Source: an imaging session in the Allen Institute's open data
# Between flashes, visual cortex pauses, rebounds and carries a trace of what it saw

A striped pattern appears for a quarter of a second, and then the screen is grey for half a second. In the primary visual cortex of this mouse, much of the action came during the grey. About 200 ms after the pattern vanished, activity had collapsed at every depth. It then came back in a wave that involved about as many cells as the pattern itself had excited. Nearly a fifth of the cells were more active in this late part of the gap than during the repeating flashes, each after one particular pattern. If that pattern had been shown many times, they went on signalling it for seconds after another had replaced it.

Such a trace may be no more than an afterimage inherited from the eye. It could still help an animal notice a change, and the mouse was being trained to do just that. But she stopped working for 18 minutes, and the pause, the rebound, the trace and the response to change all carried on. They appear to be things this circuit does whether or not the animal is working.

## The circuit and the experiment

Primary visual cortex (V1) receives signals from the eye by way of the thalamus. In the textbook circuit, these arrive mainly in layer 4 and pass up to layers 2 and 3 and down to layer 5. Many cells prefer edges of one orientation. Those called simple cells also care exactly where the light and dark stripes fall.

The mouse, a five-month-old female, made the calcium indicator jGCaMP8s in excitatory and inhibitory neurons alike, concentrated in their cell bodies. A two-photon microscope followed 3,272 cells in eight planes, each 400 µm wide, at nominal depths of 39 to 303 µm. Each plane was imaged about 11 times a second. Averaging over many flashes resolves finer timing than that. Activity is given as a percentage change in fluorescence, an indirect measure of firing.

She was at an early stage of training. A grating flashed every 750 ms, and she earned water by licking when its orientation changed by 90 degrees. Licking too early postponed the change. In an hour she saw 4,798 flashes, 225 of them changes. There were four gratings, two at each orientation. Each had a "twin", the same grating turned through 180 degrees, which the cells treated as having its light and dark stripes swapped. Five minutes of grey screen came before and after the task.

All measurements below come from this one session. Work by others is identified as such, and the mechanisms are interpretations.

## 1. The end of each flash sets off a pause and a rebound

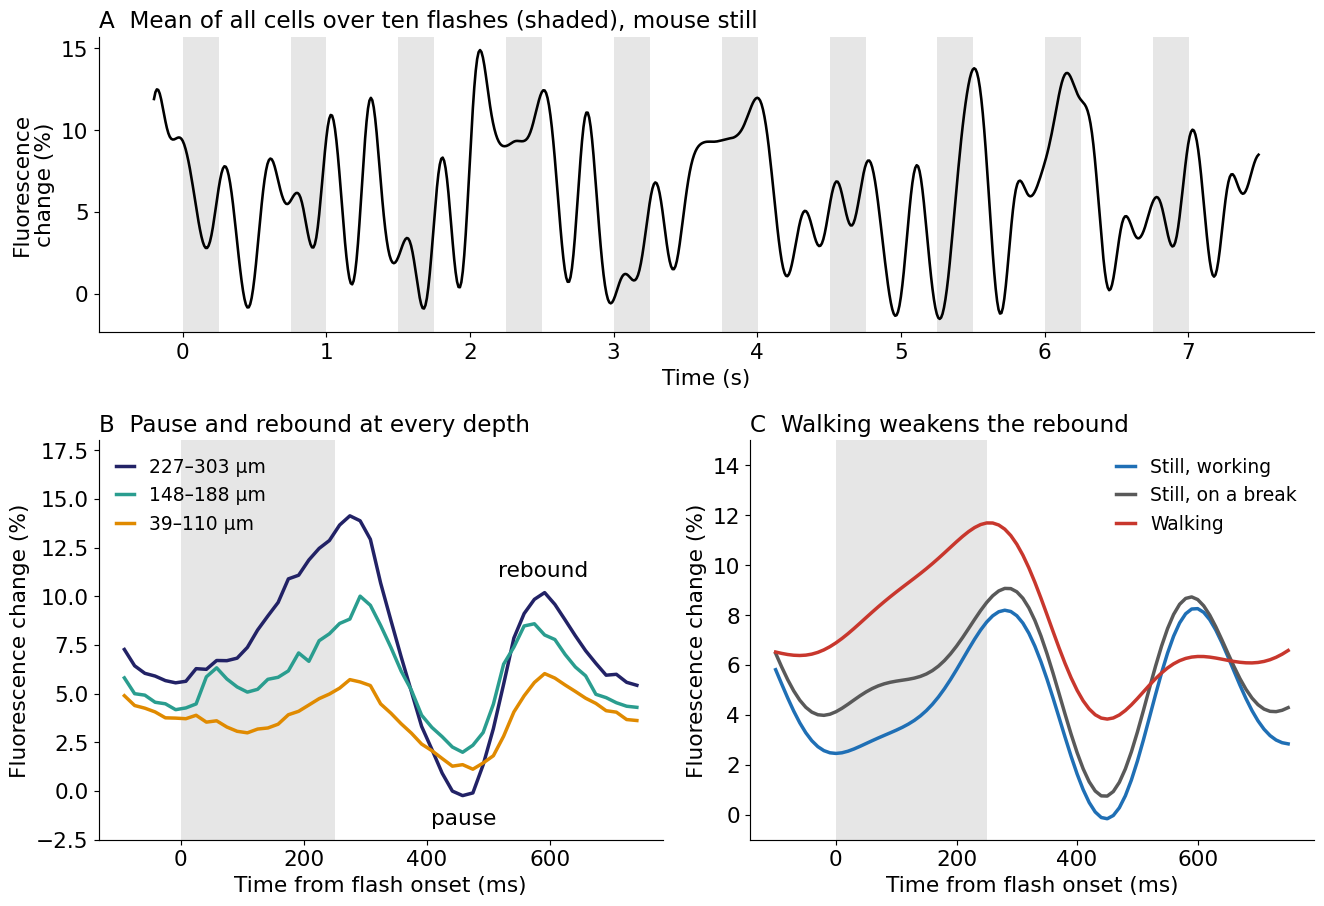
Mean activity reached 9.7% as a flash ended, fell to 1.6% about 450 ms after flash onset, and rebounded to 7.6% at about 600 ms. Its resting level on the long grey screen was 5.5%. The pause was detectable after 97% of single flashes. From pause to rebound, 85% of cells rose reliably and 3% fell. Compared with their own resting levels, 71% of cells were suppressed in the pause and 58% were raised in the rebound, about as many as during the flash (53%). In the top three planes, the rebound peaked at least as high as the response to the grating (panel B).

The trigger was the disappearance of the grating. The display happened to make some flashes one video frame shorter or longer than usual. After flashes lasting 233, 250 and 267 ms, the pause came at 432, 447 and 462 ms. It followed the end of the flash almost millisecond for millisecond. A clock started by flash onset would not behave this way.

Stray light from the surrounding tissue does not explain it, since 72% of cells still rebounded with that signal subtracted in full. Licking and locomotion do not explain it either, since it was strongest when the mouse did neither.

A likely mechanism is that the offset sends a volley into the circuit, inhibition follows, and cells fire together as it wears off. The rebound rose first in the plane that also answered the grating first, 20 to 30 ms ahead of the top planes. That hints at a rebound arriving from the thalamus, but a cortical origin remains possible.

## 2. Stillness lets the rebound become a rhythm

When the mouse sat still, 58% of flashes were followed by a second pause about 300 ms after the first. The population then rang at a little over 3 Hz, sometimes straight through the next flash (panel A above). When she walked, second pauses followed only 7% of flashes.

Movement mattered far more than participation in the task (panel C). The rise from pause to rebound was 7.3 percentage points when she was still and working, and 6.9 when she was still during her break. It shrank to 4.1 when she shuffled on the wheel while working, and to 2.2 in a few bouts of slow walking during the break, mostly because the pause became shallower. In stillness it was about the same in the first and last ten minutes.

Electrical recordings have shown a visually evoked 3–5 Hz rhythm in mouse V1 (Einstein and colleagues, 2017), and have tied such rhythms to the loop between thalamus and cortex (Nestvogel and McCormick, 2022). Similar oscillations emerge as a stimulus becomes familiar (Gao, Lim and Chubykin, 2021). The ringing here is probably a member of this family, perhaps damped by the arousal that comes with movement. One session cannot show whether earlier training produced it.

The rhythm has been reported to reduce responsiveness, but here it had no clear cost. The size of the rebound just before a change did not predict whether she caught the change. Its relation to the next visual response was small, and changed sign depending on how the rebound was measured.

## 3. Nearly a fifth of the cells prefer the gap

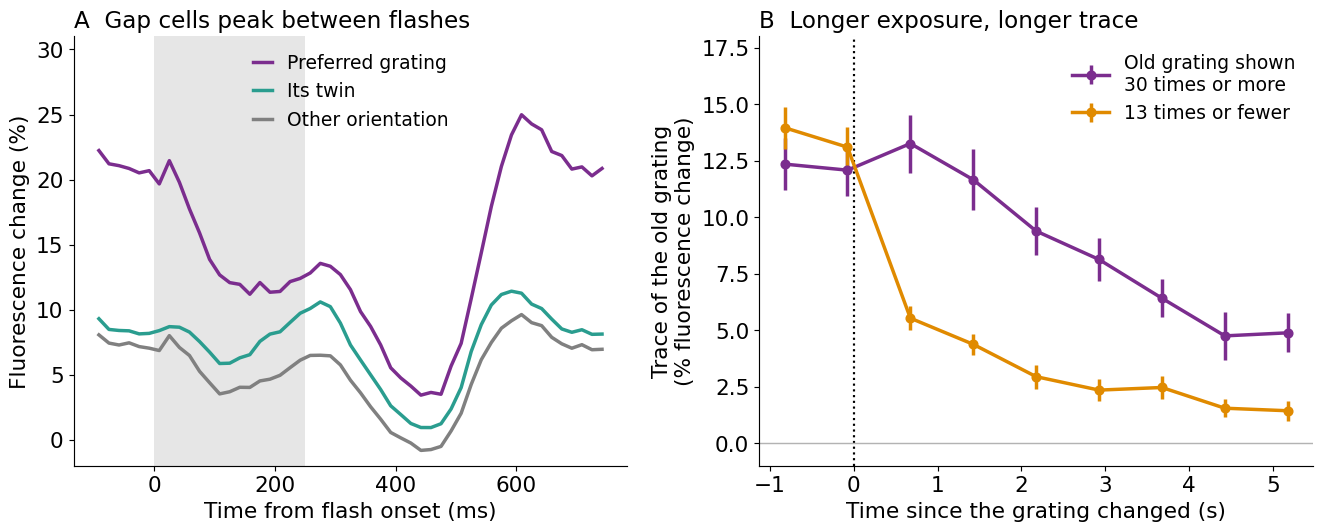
Riding on the shared rebound was a selective signal. In 585 cells, 18% of the total, activity late in the gap depended on which grating had just been shown and exceeded the cell's activity during any repeated grating. These "gap cells" were picked out on half of the trials and confirmed on the rest. Shuffling the grating labels produced only 22 to 67 such cells. They occurred at every depth, most often at 227 µm (25%) and least at 303 µm (7%). All four gratings had their own set.

After their preferred grating, gap cells reached about 22%, compared with 8–9% after the other three, including the twin (panel A). They therefore signalled the position of the stripes as well as their orientation. On the long grey screen before the task they also sat at about 8%, so the late activity was more than a return to rest. The next flash of that same preferred grating pushed them down to 12%. Only a fifth of them were excited by any repeated flash.

This signal cannot be leftover calcium from the flash, because the cells dropped to 4% in the pause and then rose again. Nor was it borrowed from surrounding tissue, where it was about one-fortieth as large.

The population as a whole identified which of the four gratings had been shown on 96% of held-out flashes, using only the last tenth of a second of the gap. The figure during the flash was 98%, and chance was 25%. Lingering calcium can help this readout, but inferred spikes alone still gave 84%. Gap cells were not the only carriers, as the remaining cells did about equally well without them.

Funayama and colleagues (2015) described a late, orientation-selective response in mouse V1 that starts about 400 ms after a brief grating and lasts up to two seconds. The gap activity probably belongs to the same phenomenon. Here it was specific to stripe position, and it was not confined to cells that ignored the flash. Across the whole population, the selective rise after the pause was about half as large again in cells that the gratings excited as in the rest.

## 4. The trace outlives the next grating, and lasts longer after long exposure

When the grating changed, the new grating's gap cells reached about three-quarters of their eventual signal in the very first gap. The old grating's cells did not simply switch off, so for a while the cortex carried both patterns.

How long depended on history (panel B above). The trace here is the lead of the old grating's gap cells over those of its twin. After 9 to 13 showings of the old grating (117 changes), it fell to 42% in the first gap after the change. After 30 or more showings (45 changes), it was undiminished in that gap. It then took two to four seconds to halve, depending on the baseline used, and survived several flashes of the perpendicular grating.

The trace had nearly the same size in the two cases just before the change. Exposure therefore mainly affected its durability. Because early licks prolonged a run, 43 of the 45 long runs came while the mouse was working, and most short ones during her break. But the relation held within her working periods alone (rank correlation 0.43).

A store that fills over tens of seconds and drains over a few suggests slow adaptation more than a memory refreshed by each flash. One guess is an afterimage: stripes falling repeatedly on the same patch of retina leave a negative copy, which shows up whenever the screen turns grey. The evidence is mixed. A negative copy should look like the twin, and 62% of gap cells did respond more to the twin's appearance than to that of their preferred grating. But across all 1,291 cells whose gap activity distinguished twins, the split was even. A cortical store remains possible, and a faint residual image on the monitor could not be ruled out.

## 5. The fastest cells crowd into one thin sheet

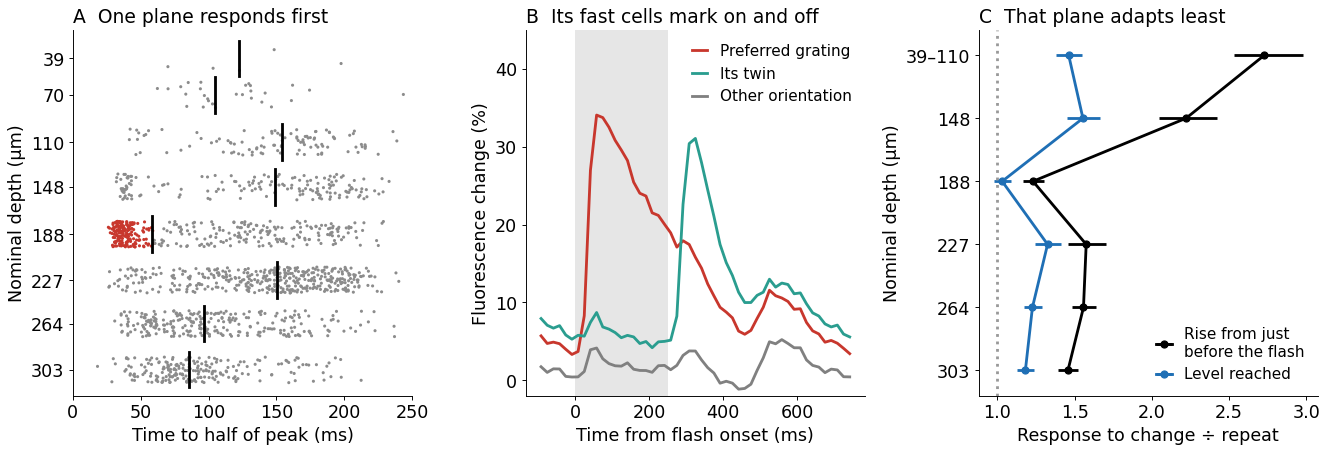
Repeated gratings clearly excited 15% of cells in the top three planes and 66% in the bottom four, although the exact figures depend on how small a response is counted. An increase with depth is known (O'Herron and colleagues, 2020). The surprise was how sharply timing changed between planes.

At 188 µm, responsive cells reached half their peak in a median of 58 ms. In the planes directly above and below, they took 149 and 151 ms. The two deepest planes were intermediate, at 86 to 96 ms (panel A). The planes at 148 and 188 µm were scanned at the same instant, so a clock error cannot account for their difference.

The early response at 188 µm came from a distinct group of 186 cells, half of the responsive cells in that plane. They reached half their peak in under 60 ms, typically about 40. All the other planes together held about as many equally fast cells, but there they made up under a fifth of those responding.

The fast cells at 188 µm behaved like simple cells (panel B). Their preferred grating raised them by 28 percentage points, while its twin raised them by less than one. When the twin disappeared, however, they jumped by 22 points, just as quickly. Three-quarters of them showed this pairing, compared with 11% of slower cells. For a cell fed by light-detecting and dark-detecting thalamic inputs, removing a pattern is much like presenting its negative.

These cells probably receive direct thalamic input, and their offset burst is a candidate trigger for the pause. The plane behaves like layer 4. The two deepest planes had larger cell bodies, about 120 µm² in cross-section against 90 in the middle planes, as expected in layer 5. Yet 188 µm would ordinarily lie in layers 2 and 3. The recorded depths may understate the true position, or the cortex may be thin under this window. The layer assignment is an inference.

## 6. The preference for change appears beyond the fast cells

V1 commonly responds more to a new stimulus than to a repeated one. Here the fast cells at 188 µm hardly did. Their response to a change was 1.05 times their response to the fifth and sixth showings (95% interval 0.99 to 1.11). The result was the same when fast cells were identified from change flashes alone. Their slower neighbours in the same plane had a ratio of about 1.7.

The ratio was 2.7 in the top three planes, 2.2 at 148 µm and about 1.5 in the three deepest planes (panel C above). Part of this reflects the gap activity, because a repeated flash starts from a raised baseline. Measured by the level reached, the ratios were smaller: about 1.5 in the upper planes, 1.0 at 188 µm and 1.2 to 1.3 below. On either measure the input-like plane favoured change least and the upper planes most.

This adaptation was complete after one flash, and even overshot. Outside the fast group, with the mouse still and not licking, the second showing evoked only 78% as much as the fifth and sixth.

The earliest cortical signal thus reports a grating about equally well whether it is new or old. The emphasis on change is probably added within cortex, by synapses that weaken with use or by inhibition recruited by the previous flash. The recording cannot separate the two.

## 7. The mouse stops answering while the cortex keeps signalling

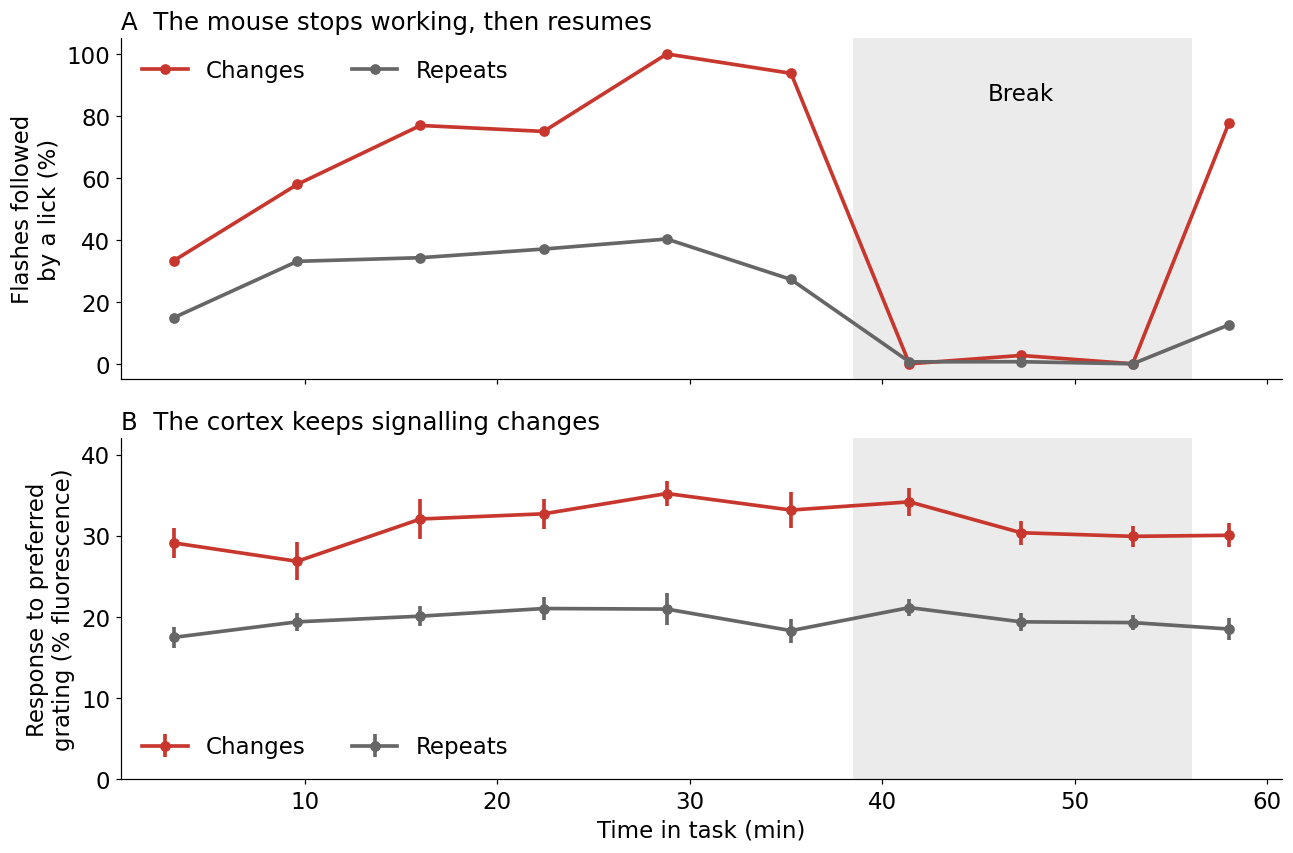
While working, the mouse licked after 70% of changes and 28% of comparable repeats, so she discriminated but often guessed. Her hit rate rose from 51% in the first 21 minutes to 95% in the next 17, while licks after repeats rose from 23% to 36%. Then she abruptly stopped, and answered just one of the next 107 changes. In the final four minutes she resumed and caught 14 of 18.

The response to changes during the break was 1.01 times that on rewarded changes (95% interval 0.93 to 1.09). A readout trained on the working periods told changes from repeats with 94% accuracy during the break. The selective signal of the gap cells was also similar, at 14 percentage points while she worked and 13 while she rested. The overall pattern of activity did shift during the break, but it only partly shifted back when she resumed, so slow drift may have contributed.

The 34 changes she missed while working evoked 7% less activity in responsive cells than those she caught, a difference within chance. Averaged over all cells, however, the rise was about a quarter smaller, so a modest link to her choices remains possible. The strength of the gap signal beforehand did not predict success.

Her long break, at least, was not a failure of this patch of V1 to register the changes. Its cause probably lay in circuits concerned with motivation and action. That does not mean V1 was unnecessary for the task, only that its signal was available throughout.

## 8. The resting cortex also pauses

On the long grey screens, the population dipped by itself about ten times a minute. Nearly all dips came while the mouse was still, as she was for about four-fifths of that time. Unlike the pauses after flashes, they were not followed on average by an overshoot.

Cells that recovered most from these dips also tended to rebound most after flashes (correlation across cells 0.43). But their response to the gratings, measured from the low point of the pause, matched the recovery nearly as well (0.40). And the rebound was predicted just as well by how strongly a cell followed ordinary shared fluctuations at rest (0.50). The rebound therefore seems to draw most on cells that generally follow the crowd, rather than on a special set. Whether the two kinds of pause share a mechanism is open.

Otherwise, resting activity was weakly shared. Before the task, correlations between cells in a plane fell from about 0.05 at separations of 15–30 µm to about 0.03 beyond 300 µm. Preferences were largely intermingled. Close neighbours shared an orientation 50–51% of the time, which is chance, except in the deepest two planes, where the figure was 56%.

Gap cells that preferred the same grating were slightly more correlated at rest (0.038) than those preferring different orientations (0.031) or twin gratings (0.028). The difference exceeded shuffles and was present before the day's first flash. These groups probably share inputs or connections that predate the session.

## What the circuit does

In this mouse, each flash met a cortex still occupied with the last one. A sheet of fast cells reported the appearance and disappearance of the stripes with little regard for history. Cells above and below it emphasised what was new. Each disappearance briefly quieted every depth imaged, and the activity that returned carried a record of the recent past, more durable the longer the pattern had been shown. Movement altered the rhythm of this cycle, while the decision to work for water changed it little. Where the trace is stored, and whether the animal learns to use it, are questions for other experiments.

